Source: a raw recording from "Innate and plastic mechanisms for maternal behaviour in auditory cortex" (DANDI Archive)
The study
The authors imaged calcium in excitatory or inhibitory neurons of the auditory cortex of female mice (mothers, pup-naive virgins and virgins co-housed with a mother and litter) while playing pure tones, recorded pup distress calls, and calls morphed to be faster or slower. They ask how much of the cortex's sensitivity to pup calls is innate, and how experience with pups and oxytocin shape it.

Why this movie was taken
It is one recording of many, not chosen for what it shows, and may be uneventful. It shows the left auditory cortex of a lactating mother (M001, C57BL/6) in vivo, by two-photon imaging of a calcium indicator (not named) in excitatory neurons; a cell brightens as calcium rises with firing. Pup calls with changed intervals between syllables were played, but sound times are not stored, so no brightening can be matched to a call. One grey panel; 230 frames, about 0.26 s apart, 0 to 58.62 s, from raw frames 62-295 of 820. A centred running mean of 5 frames (1.3 s) and 1.1 px smoothing blur fast events; fine flicker is photon noise. Contrast is fixed; motion and bleaching are uncorrected. Scale unknown; the picture may be rotated or mirrored.

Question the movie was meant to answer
Do excitatory neurons in a mother's auditory cortex change in calcium while tempo-morphed pup calls are played, and if so which cells, when and how strongly?

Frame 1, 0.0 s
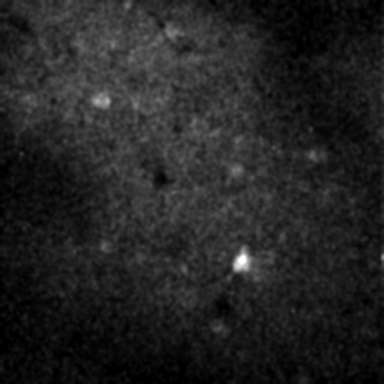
The tissue is the left auditory cortex of a lactating mother, where excitatory, mostly pyramidal, neurons carry a calcium indicator. When such a cell fires, voltage-gated channels admit calcium, which lights the indicator within a fraction of a second and is then pumped out over a second or so, so brightness is a slow echo of spiking. In other work on rodent auditory cortex, sound responses in the superficial layers are sparse, and motherhood strengthens responses to pup calls, with oxytocin thought to shift the balance of inhibition and excitation. Calls with altered syllable intervals probe how widely these neurons accept changes in call tempo.

At the start most excitatory neurons are quiet, or too dim to separate from the neuropil, the mesh of axons and dendrites that gives the diffuse haze. One cell far outshines the rest; its tapered top suggests a pyramidal soma with the base of a dendrite. It could be firing, or may simply hold much indicator or chronically high calcium; one frame cannot tell. A second, weaker cell and a few faint somata also stand out. The dark gaps are probably blood vessels, which exclude the indicator, while the broad dim margins more likely reflect uneven expression, vessel shadow or illumination than silent cortex.

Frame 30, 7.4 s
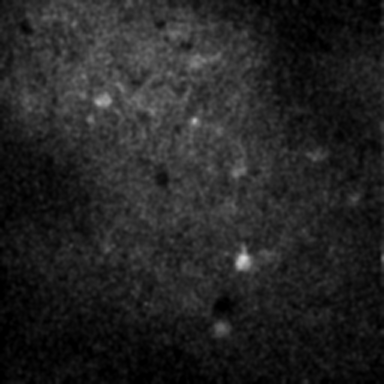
A few cells and fine processes now show brief, staggered calcium rises while most of the population stays quiet, as sparse superficial-layer firing would predict. A soma beside the second-brightest cell emerges at about 2.6-3.6 s and has nearly faded by 6.1 s, consistent with a short burst of spikes followed by calcium clearance. A central soma brightens from 3.1 to about 4.6 s, then dims; the cell next to the lower vessel rises in two steps, to 3 s and again to a higher peak near 5.9 s, so it probably fires twice. The brightest neuron dims until about 4.6 s, recovers to a peak at 6.1 s and dims again, so its signal is not simply fixed.

Two widely separated puncta, far smaller than somata, give the sharpest event. They rise from near nothing at about 3.6 s, peak together at 4.4 s and lose most of their calcium by 6.1 s; another punctum appears from 6.7 s, along with faint threads. These are probably dendrites crossing the plane or axonal boutons, and the shared timing hints at one cell or common input. The surrounding neuropil pattern stays much the same, which makes a focus shift an unlikely source of the paired flash, though it could reveal the faintest threads.

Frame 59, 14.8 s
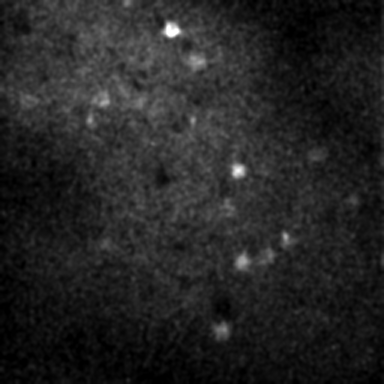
Different excitatory neurons take over as the most active, so firing stays sparse rather than becoming one synchronous response. The cell below the top soma fires first, peaking at 8.2 s. The formerly brightest neuron then surges from about 9 s, stays high to 11.3 s and declines below several others, which strengthens the view that its brightness partly reflects firing. The small body beside the second-brightest cell starts slightly earlier, peaks near 9.5 s and fades sooner; the soma on that cell's other side climbs to a lower peak at 10.8 s.

Near the top, a barely visible soma jumps to strong brightness between 11.3 and 12.5 s. The cell below it rises again, peaking at 12.3 s, and the upper neuropil brightens by about a tenth, so these neighbours probably share input. The top soma then dips at 13.6-13.9 s and recovers to a second peak near 14.6 s: it fires repeatedly rather than holding calcium from one burst. The central soma climbs in steps from 11.3 s, with a plateau at 13-14 s, as if calcium from successive bursts is accumulating. The cell by the lower vessel has a fresh peak at 13.1 s.

Beside the surging neuron, a ring-like soma peaks at about 12.8 s, probably with indicator excluded from its nucleus; a small third body follows from 14.1 s. Shared input could explain this order, but three cells do not establish a spreading wave. Such cell-specific timing makes a whole-field focus shift unlikely; call-evoked and spontaneous firing remain indistinguishable.

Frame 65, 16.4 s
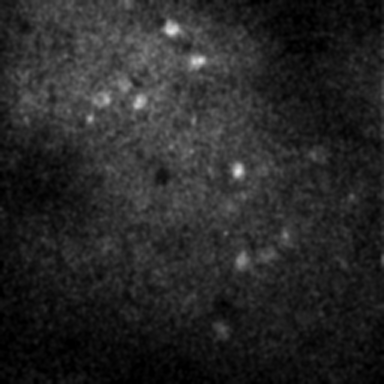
Calcium activity shifts to a small group of excitatory neurons in the upper cortex while several lower cells quieten. The clearest recruit is a soma close to the ring-shaped cell of the upper group, the one that fired briefly at about 3 s. Barely above the neuropil at 14.8 s, it emerges by 15.6 s and is still climbing at 16.4 s, a ramp that suggests several spikes adding calcium, though the running mean also slows its apparent onset. A neighbour beside a small vessel rises with it, and the cell just below the bright top soma strengthens from about 16.1 s. The upper neuropil brightens by roughly 15% over the same second, so the recruits are probably embedded in a wider wave of input to this part of the cortex. A slight sideways movement of the tissue soon after means a body movement or change in arousal could be its source.

The top soma finally declines, as expected if firing slows and calcium is cleared. The central soma peaks at about 15.4 s and loses part of its calcium by 16.1 s. The three-cell row and the cell by the lower vessel also fade, so the row's last member had only a brief rise. Opposite changes in the two adjacent top cells, with an otherwise steady neuropil pattern, point to separate firing rather than a change of focus.

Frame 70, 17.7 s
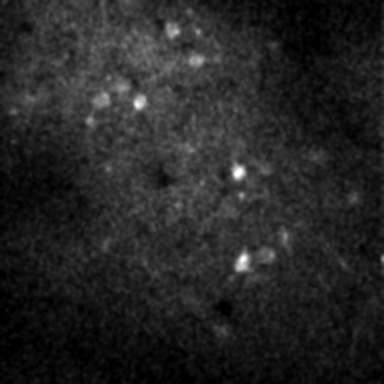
The tapered neuron in the lower row fires again. It is dim until 16.9 s, then climbs from 17.2 s to become one of the brightest cells by 17.7 s, so its earlier surge was not a one-off. The adjacent ring-shaped soma has only begun to rise. The row's small third member recovers first, from about 16.4 s, and peaks near 17.4 s, before the tapered cell is fully active. The earlier order is therefore not repeated, which argues against a wave travelling along the row; shared input arriving at different times, or independent firing, fits better.

The upper recruit brightens to a peak at about 17.4 s, its neighbour by the small vessel peaks at 16.9 s, and the central soma regains calcium to peak near 17.4 s. The cell below the top soma also peaks at 16.9 s and then falls, while the top soma keeps fading. The neuropil brightening peaks at 16.6-16.9 s and is largely over by 17.9 s, so several upper cells reach their peaks with it or shortly after.

A punctum just below the central soma appears by 16.4 s, peaks at 17.2 s and is already fading at 17.7 s. It could be a dendrite of that soma, but the soma's equally strong peak at 15.4 s lit no such spot, so another cell's process is more likely.

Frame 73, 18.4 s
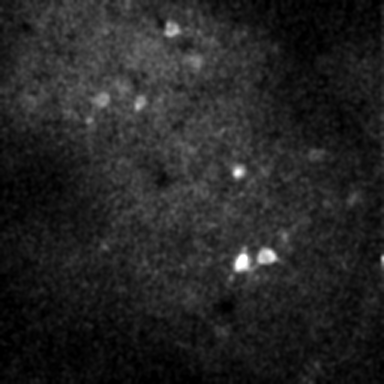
The ring-shaped neuron in the lower row now joins its tapered neighbour in strong activity. Its calcium climbs in every frame from 17.7 s to 18.4 s, while the tapered cell brightens further. Its rise lags by about half a second. The tapered cell has now led this neighbour twice, which fits shared input reaching the two at different strengths or delays, or one exciting the other, but two episodes cannot separate these from chance. A body cut off by the field's edge, level with the row, brightens in step with the tapered cell, so the same drive may reach farther than the pair. The third member of the row fades, having peaked first, so the activity does not travel along it.

Meanwhile the upper recruit dims steadily and the central soma declines, probably as firing slows and calcium is cleared. The punctum below the central soma almost disappears, falling faster than the soma. The top soma instead begins to recover slightly, so its firing has not stopped. With some upper cells falling, another rising and the lower pair surging, the changes are cell-specific.

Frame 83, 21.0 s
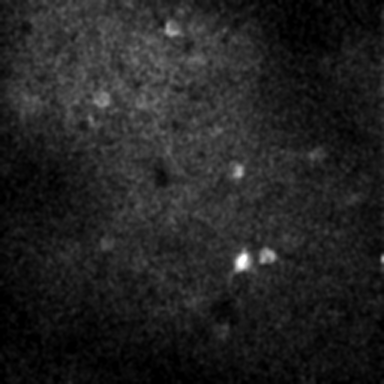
Firing in the lower pair separates: the ring-shaped neuron peaks and winds down while its tapered neighbour stays strongly active. Both are near their brightest at 18.9-19.2 s. The ring-shaped cell then dims in steps from 19.7 s until its dark, probably nuclear, centre shows again. The tapered cell dips slightly at about 20.2 s and recovers by 21 s, so it probably keeps spiking, although display saturation could hide a modest fall. Shared input, if present, therefore does not set how long each cell stays active.

The upper recruit sinks almost into the neuropil by about 20.2 s. The central soma loses about half of its extra calcium by 19.2 s, then holds the rest to 21.0 s, which suggests that it falls to a lower firing rate instead of going silent. The top soma makes a small second rise, peaking at 19.2-19.7 s, before fading.

A punctum level with the central soma, to one side of it, shows at 19.5-20.5 s. It is not the spot seen earlier below that soma, which stays dark, so at least two fine processes near this cell light independently of each other and of the soma. They probably belong to other neurons, as dendrites or boutons.

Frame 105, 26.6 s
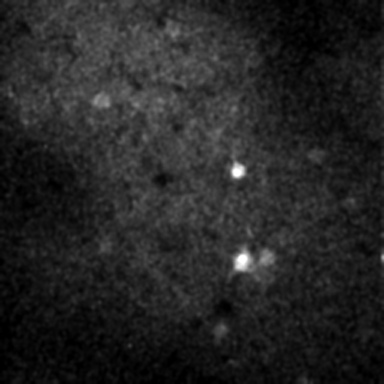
The central soma fires strongly after a quiet spell. Its calcium falls almost to neuropil level by 24.8 s, starts up at 25.6 s and by 26.6 s rivals the brightest cells. A fine process above it, probably a proximal dendrite, shows at the same time.

The lower pair now swaps activity. The tapered neuron falls through 23.8-25.6 s, so its long episode does end, then surges at 26.6 s. Its ring-shaped neighbour instead recovers to a peak near 24.1 s, stays active to 25.6 s and dims as the tapered cell returns. That argues against fixed shared drive or a constant leader. The neuropil pattern stays steady across the exchange, so it probably reflects the two cells' own firing.

A soma beside the upper ring-shaped cell, the earlier recruit, rises modestly at 22.8-25.1 s, then fades, while the top soma subsides. A punctum above the central soma peaks at about 22.5 s while that soma is dim, so it probably reports another cell's process or bouton.

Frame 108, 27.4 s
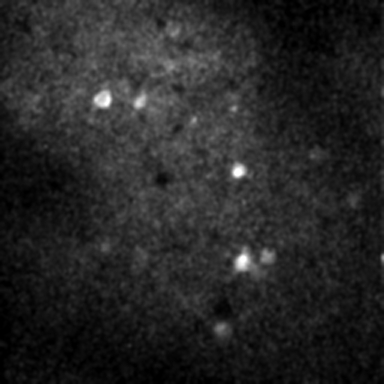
Two neighbouring excitatory neurons in the upper cortex become active almost together while the central soma and the lower tapered neuron stay bright, so several separate cells are now high at once. The upper ring-shaped cell gains calcium in every frame from 26.6 to 27.4 s, first along its rim, as expected if its nucleus holds little indicator. The soma beside it, one of the earlier recruits, emerges from the neuropil at 26.9 s and strengthens into an elongated body. Both probably fired bursts. The neuropil also brightens, by about a tenth above and around these cells, which makes shared input plausible, although a slight movement of the tissue or a change of arousal could accompany it. The running mean could hide a lag between the two.

The central soma holds its calcium, implying continued spiking, while the process above it fades by 27.1 s. Two puncta above it sharpen by 27.4 s. The cell by the lower vessel has doubled or more since 26.6 s, so it joins the active group rather than merely brightening slightly.

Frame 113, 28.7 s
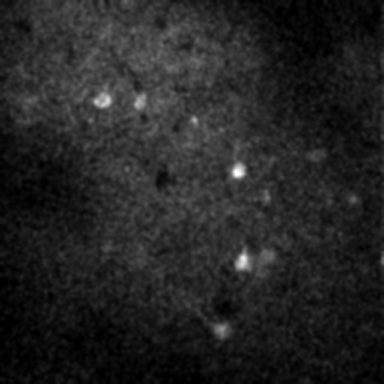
The two upper neurons wind down together, as expected when a burst ends and pumps clear the calcium. The ring-shaped cell holds to 27.9 s, then dims in each frame to 28.7 s until its dark, probably nuclear, centre returns; its elongated neighbour fades over the same period. Having risen and fallen almost together, they probably shared input here. They are not tightly coupled, however, because the neighbour's earlier bursts at about 11 and 17 s left the ring-shaped cell unchanged.

The central soma stays bright, so it probably keeps spiking, with only a modest dip near 28.4 s. The process above it faintly reappears by then. The lower tapered neuron dims somewhat and its ring-shaped neighbour fades further, while the cell by the lower vessel reaches its peak at about 28.2 s and shows a thin process, probably a dendrite.

Of the two puncta above the central soma, one is nearly gone by 27.9 s and the other peaks near 28.2 s, so they probably belong to different processes. The neuropil brightening subsides as the upper pair fades.

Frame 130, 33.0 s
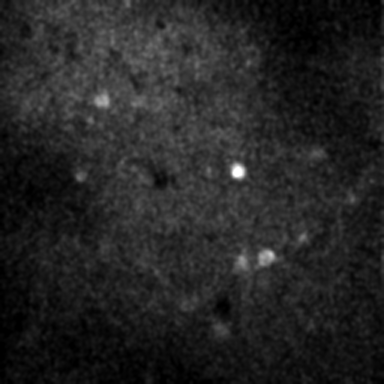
The central soma keeps firing and gains more calcium while most other active neurons wind down. It brightens from 29.4 to about 30.7 s and is still near its peak at 33.0 s, over six seconds after this episode began. One burst should clear faster, so repeated spiking is likely; the cell's near-silence at 24.8 s argues against permanently high calcium.

The tapered neuron fades, mostly by 30.7 s, as do the cell by the lower vessel and, more slowly, the upper pair. The lower ring-shaped neuron stays dim through 32.3 s, then surges by 33.0 s together with a small body farther out. This body lies beyond the row's third member, which stays dark, so a fourth cell or process is recruited. The tapered cell does not take part, so it is unlikely to be a necessary driver; shared input to the other two is possible.

A previously faint body far from this row rises from 31.7 s to a peak at 32.8 s, as a short burst would produce. The side punctum level with the central soma, seen at about 20 s, lights again at 32-33 s while the soma's calcium is slowly falling, further evidence that it belongs to another process.

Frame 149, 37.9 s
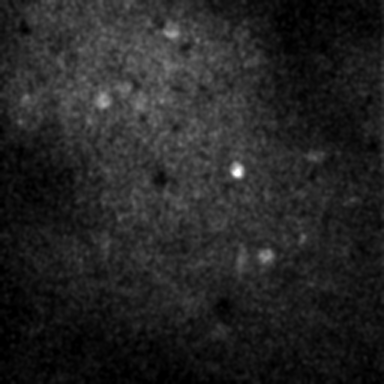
The shared burst of the lower ring-shaped neuron and the small body beyond the row peaks and winds down, and the central soma's long episode finally weakens. Both lower cells reach their brightest near 33.8 s, and the lower neuropil brightens by about a tenth just before, at 33.3 s, while the upper neuropil hardly does. Local shared input is therefore plausible. The small body loses half its calcium by about 35 s and is weak by 36.3 s, whereas the ring-shaped cell dims gradually to 37.9 s, so it probably keeps firing at a falling rate or clears calcium more slowly. The tapered neuron stays weak throughout and the row's third member stays dark, so neither is needed for this event.

The central soma holds to about 34.6 s, loses calcium until 37.1 s, then partly recovers at 37.9 s, probably with renewed spiking. The distant body fades by 34.6 s, as does the cell by the lower vessel, more slowly.

At 37.9 s the top soma and a small neighbour of the upper ring-shaped cell begin to rise together after a long quiet, with the upper neuropil brightening around them. This looks like the start of a new burst of upper activity.

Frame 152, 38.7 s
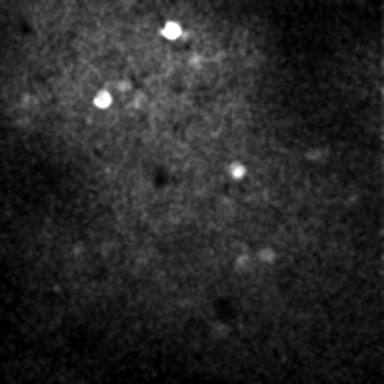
A group of excitatory neurons in the upper cortex fires almost together, the most synchronous event so far. The top soma and the small neighbour of the upper ring-shaped cell are already climbing steeply at 38.1 s; the top soma brightens first along its rim and is at display saturation by 38.4-38.7 s. The cell below the top soma and the upper ring-shaped cell follow at about 38.4-38.5 s, the latter surging by 38.7 s. Such steep rises suggest rapid spike bursts. The stagger of roughly half a second could be a real lag or a weaker start blurred by the running mean.

The upper and middle neuropil brightens by about 13-20% in the same second. In other cortex, neuropil calcium pools the activity of axons and dendrites from many neurons (PMC5519560), so these cells probably ride on a common volley of input. Whether this was a call, a spontaneous event or arousal cannot be told, and a slight movement of the tissue accompanies it.

The activity remains selective in the lower cortex. The central soma stays active, regaining calcium from 37.1 to about 38.5 s, while the lower ring-shaped cell keeps fading and the tapered neuron stays weak.

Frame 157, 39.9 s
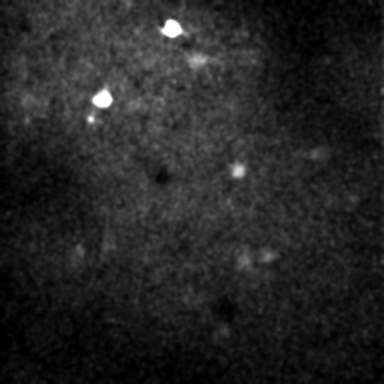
The two strongly active upper neurons hold very high calcium, so they probably keep spiking, though display saturation could hide any decline. The ring-shaped cell's slightly darker interior fills in by 38.9 s. A thin process leading from it becomes clearer at 39.2-39.7 s, probably a dendrite loaded with calcium by the same firing, then fades by 39.9 s while the soma stays saturated.

A small body on the cell's opposite side is barely visible at 39.4 s and bright by 39.9 s. It is the same one that fired at about 9.5 s, when the ring-shaped cell was quiet. It is therefore probably a separate cell or process with its own firing rather than a dendrite lit by this soma; the lag of more than a second is also far too long for back-propagating spikes.

The group's other members end sooner. The ring-shaped cell's small neighbour peaks at 38.9 s and is gone by 39.9 s, and the soma below the top cell peaks at 39.4 s, consistent with shorter bursts. A faint body far away in the lower cortex also rises and peaks near 39.4 s. The central soma loses calcium, and the neuropil brightening subsides.

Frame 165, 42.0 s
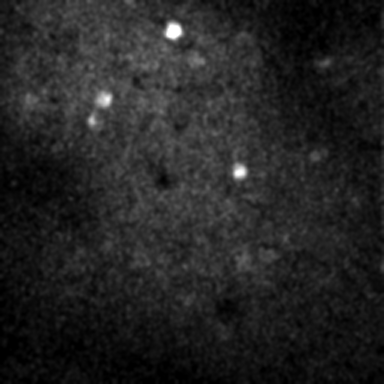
The two upper neurons part ways: the ring-shaped cell's burst ends while the top soma still holds very high calcium. The ring-shaped cell stays saturated to 40.2 s, drops clearly by 40.7 s and falls to a plateau at about 41.5-42.0 s, as expected when spiking slows and calcium is cleared, perhaps with weak firing continuing. The top soma's bright area shrinks only slightly by 42.0 s, so it probably fires longer. Any input that they share therefore does not set how long each stays active.

The small body beside the ring-shaped cell keeps gaining calcium, peaks near 40.7 s as that soma falls, then halves by 41.5 s. This opposite trend fits a neighbouring cell or process with its own brief burst.

The central soma recovers from about 41.2 s, suggesting renewed spiking, while the soma below the top cell and the lower row subside. A faint body near the edge of the expressing area emerges by 41.7 s and keeps climbing to 42.0 s. It rises alone against a steady neuropil pattern, so it is probably another neuron beginning to fire.

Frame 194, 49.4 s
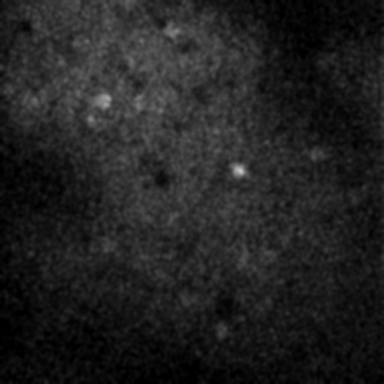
The excitatory neurons return to near quiet as the last strong episodes end one cell at a time. The top soma falls first: it leaves saturation by 43.3 s and is almost lost in the neuropil by 46.8 s. This decline over several seconds is slower than clearance after one short burst, so firing probably tapered off or a large calcium load took longer to pump out. The upper ring-shaped cell holds its plateau to about 43 s and then dims until its probably nuclear dark centre shows. The faint body near the edge of the expressing area peaks at 42.5 s and fades over the next few seconds.

The central soma instead peaks near 44 s, sags, peaks again near 46.1 s and loses much of its calcium only by 49.4 s. The second peak implies renewed spiking rather than slow clearance, and the independent timing argues against defocus or bleaching as the main cause.

Small signals still arise. A faint body below the central soma, also seen near 13.8 s, peaks at 45.8 s and then fades; the recruit beside the ring-shaped cell brightens briefly at 48.1 s. The cell by the lower vessel rises slightly by 46.8 s. Their rise-and-fall shapes fit weak firing.

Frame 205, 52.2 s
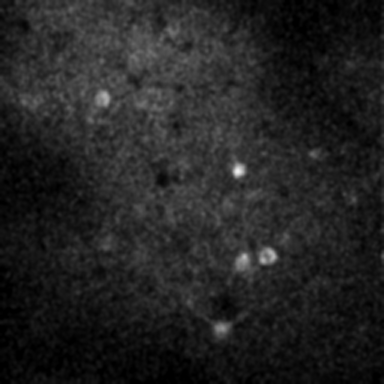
Firing returns to the lower cortex cell by cell. The neuron beside the lower vessel starts first: its calcium climbs from 50.4 s to about 51.2 s and then holds, so it probably keeps spiking. By 52.2 s two thin processes diverge from its soma around the vessel, probably dendrites filled with calcium by back-propagating spikes, although sharper focus could also reveal them. The central soma regains calcium over the same period, reaching near saturation by 51.2 s, so its decline at 49.4 s was only a pause.

The lower pair stays in the neuropil until 51.2 s. The ring-shaped cell then appears by 51.7 s, bright around its probably nuclear centre, and the tapered cell follows strongly by 52.2 s. This reverses their early order, further weakening the idea of a fixed leader; common input with variable delays remains plausible. The upper ring-shaped cell and the haze change little, so a field-wide brightening does not explain these rises.

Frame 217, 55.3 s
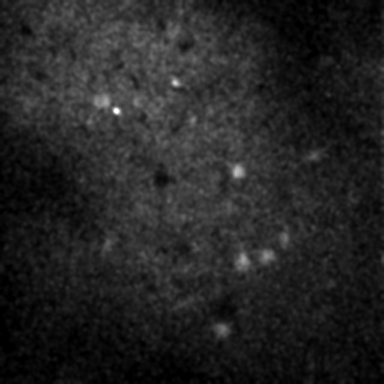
The lower row's activity passes to its small third member as the first two cells wind down. The tapered cell peaks near 53.0 s, with a short process below it, while the ring-shaped cell peaks slightly earlier, at about 52.7 s. The small body then rises from 52.7-53.0 s, peaks at about 53.8 s and mostly fades by 55.3 s, suggesting a brief late burst. This is the nearest the row comes to firing in sequence. Because the third cell has otherwise fired ahead of its neighbours, followed them or stayed out, a fixed relay is unlikely.

In the upper cortex, the same two well-separated puncta that flashed together at 4.4 s return after almost 50 s of darkness. They emerge together at about 54.0-54.3 s, peak at 55.0 s and stay bright to 55.3 s, at nearly their earlier strength. The ring-shaped soma beside one of them does not brighten. A second joint flash at the same two sites makes it likely that they are dendrites or boutons of one neuron whose soma lies outside the plane, or that they share an input; the steady neuropil pattern argues against a focus shift.

The central soma stays active, though weaker, and the cell by the lower vessel begins to lose calcium after about 53 s.

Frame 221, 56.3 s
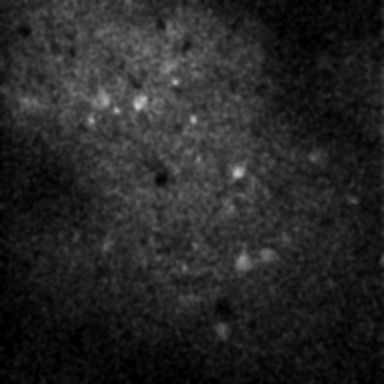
A single excitatory neuron in the upper cortex now fires while the lower row continues to quieten. This soma, the earlier recruit near the upper ring-shaped cell, is barely above the neuropil at 55.3 s. It gains calcium in each frame, first along one side, and is the brightest of the upper cells by 56.3 s, as expected if a burst adds calcium. The ring-shaped cell hardly changes, so the two do not always fire together, which weakens the case for tightly shared input. The neuropil brightens around them, by about a tenth in the upper cortex and about 15% in the middle, so a broader input probably arrives even though only this soma responds strongly.

The paired puncta fade together from about 55.3 s, each losing about half its signal or more by 56.1 s, as expected if they report one neuron or common input. Two other small sites, one on each side of the active soma and both active earlier in the movie, strengthen by 55.8-56.3 s, probably as other processes or small cells become active with the neuropil. The lower row's third member sinks almost into the neuropil and the lower-vessel cell dims, while the central soma stays active.

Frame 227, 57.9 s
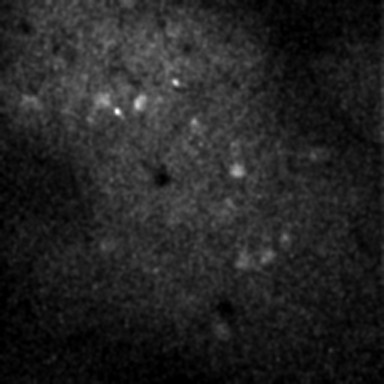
Calcium returns to the pair of thin processes in the upper cortex while the nearby active neuron holds near its peak. The two well-separated puncta brighten together from 56.6-56.8 s and are strongest by about 57.3 s, each with a short tail, as expected of dendrites or axons crossing the plane obliquely. This is their third joint rise, counting 4.4 and 55.0 s, and they have not lit clearly apart, so one neuron or a common input is the best explanation. The flanking puncta fade as they rise, which suggests that those belong to other processes; the surrounding neuropil pattern does not shift with the exchange.

The upper soma fades only slightly from about 56.6 s and stays well above the neuropil, so slower spiking or unfinished clearance is plausible. The tapered cell loses calcium and sinks toward the neuropil by 57.1 s. The central soma remains active but somewhat weaker. The lower row's third member reappears faintly by 56.8 s and persists, perhaps with weak firing.

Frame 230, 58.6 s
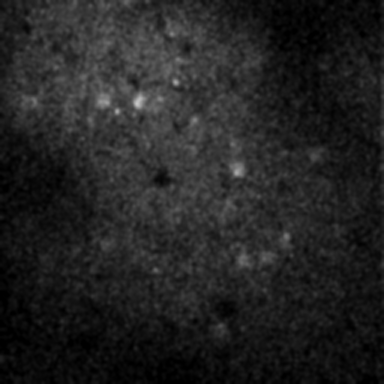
The paired upper processes lose calcium together while the nearby active soma holds its level. Both puncta dim in every frame from 57.9 to 58.6 s, the one beside the upper ring-shaped cell more steeply, and their short tails become hard to see. This is the end of their third shared rise and fall, as expected if they belong to one neuron or receive common input, with calcium cleared quickly from thin processes.

The active soma barely changes, so it probably still fires or has not finished clearing its calcium. The central soma dims slightly but remains above the level of its quiet spell near 24.8 s, and the lower row stays weak, its middle cell fading a little. The recording ends with a few cells active at different levels and the last neuropil brightening largely over. Activity in this field is sparse and cell-specific, with occasional moments when upper cells and neuropil rise together; without sound times none of it can be attributed to the pup calls.

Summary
In this mother's auditory cortex, excitatory neurons admit calcium when they spike and then pump it out, so the indicator gives a slow, smoothed echo of firing. Activity stayed sparse: about fifteen somata and small bodies changed clearly. The tapered lower neuron was brightest at 0 s and surged again near 10, 18-22, 27 and 53 s; its ring-shaped neighbour joined at 18.4-19.2 s and fired without it at 33.8 s. The top soma fired from about 12 s. The central soma went nearly silent at 24.8 s, held very high calcium from 26.6 to about 34.6 s, and never returned to its quiet level. At 38.1-38.7 s at least four upper cells fired almost together, and the top soma outlasted the ring-shaped one. By 49.4 s most cells were quiet. The lower row then reactivated at 51.7-54.3 s, and an upper soma became active from 56.3 s to the end. Small groups mostly took turns, but the neuropil was not flat: it brightened briefly, by about 10-20%, in the upper cortex near 12, 16.6, 27.5, 38.8 and 56 s, and in the lower cortex near 33.3 s.

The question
The movie answers this partly. Excitatory neurons do change in calcium during the recording: the lower pair, central soma, top soma, upper ring-shaped cell and its neighbour all swing from weak to strong signal. Clear examples are the lower pair at 18.4 s against 49.4 s, the top soma at 38.7 s against 46.8 s, and the central soma, whose excess over the surrounding neuropil grew at least sixfold between 24.8 and 30.7 s. The brightest peaks saturate the display, so strengths there are minima. The tissue barely moved sideways and the neuropil pattern stayed steady, so a large focus shift is unlikely, though a small one cannot be excluded. Whether the calls, or their tempo, caused any rise cannot be answered: sound times are missing, and in awake mouse auditory cortex synchronous population events also occur without sound (PMC9534770).

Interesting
First, two well-separated upper puncta flashed together three times (4.4, 55.0 and 57.3 s), stayed dark together for nearly 50 s between, and followed each other over the whole movie (r = 0.95). They are probably processes of one neuron outside the plane, or share an input. Confidence is moderate to high that they are coupled, lower on why. Volumetric imaging with a calcium-insensitive structural label would test this.

Second, several upper cells rose with the neuropil, most clearly at 38 s. The top soma's rises matched those of the cell below it better than in any of 199 time-shifted comparisons. The lower row was looser: its tapered and ring-shaped cells were only weakly coupled and its third member followed neither, although a body cut off by the field's edge tracked the tapered cell closely (r = 0.94). Common input is plausible, but slight tissue movement accompanied some neuropil rises, so arousal or body movement is a rival cause. Confidence is moderate. Recording sound times, movement and pupil over all 820 frames would separate these.

Third, the central soma stayed above its earlier quiet level from 26.6 s to the end, with repeated peaks near 30.7, 39, 44, 46 and 52 s. It may fire persistently, follow repeated sounds, or clear calcium slowly; the fresh peaks favour repeated firing. I am fairly sure the elevation is real, but not of its cause. Cell-attached recording during imaging, with and without sound, would settle it.

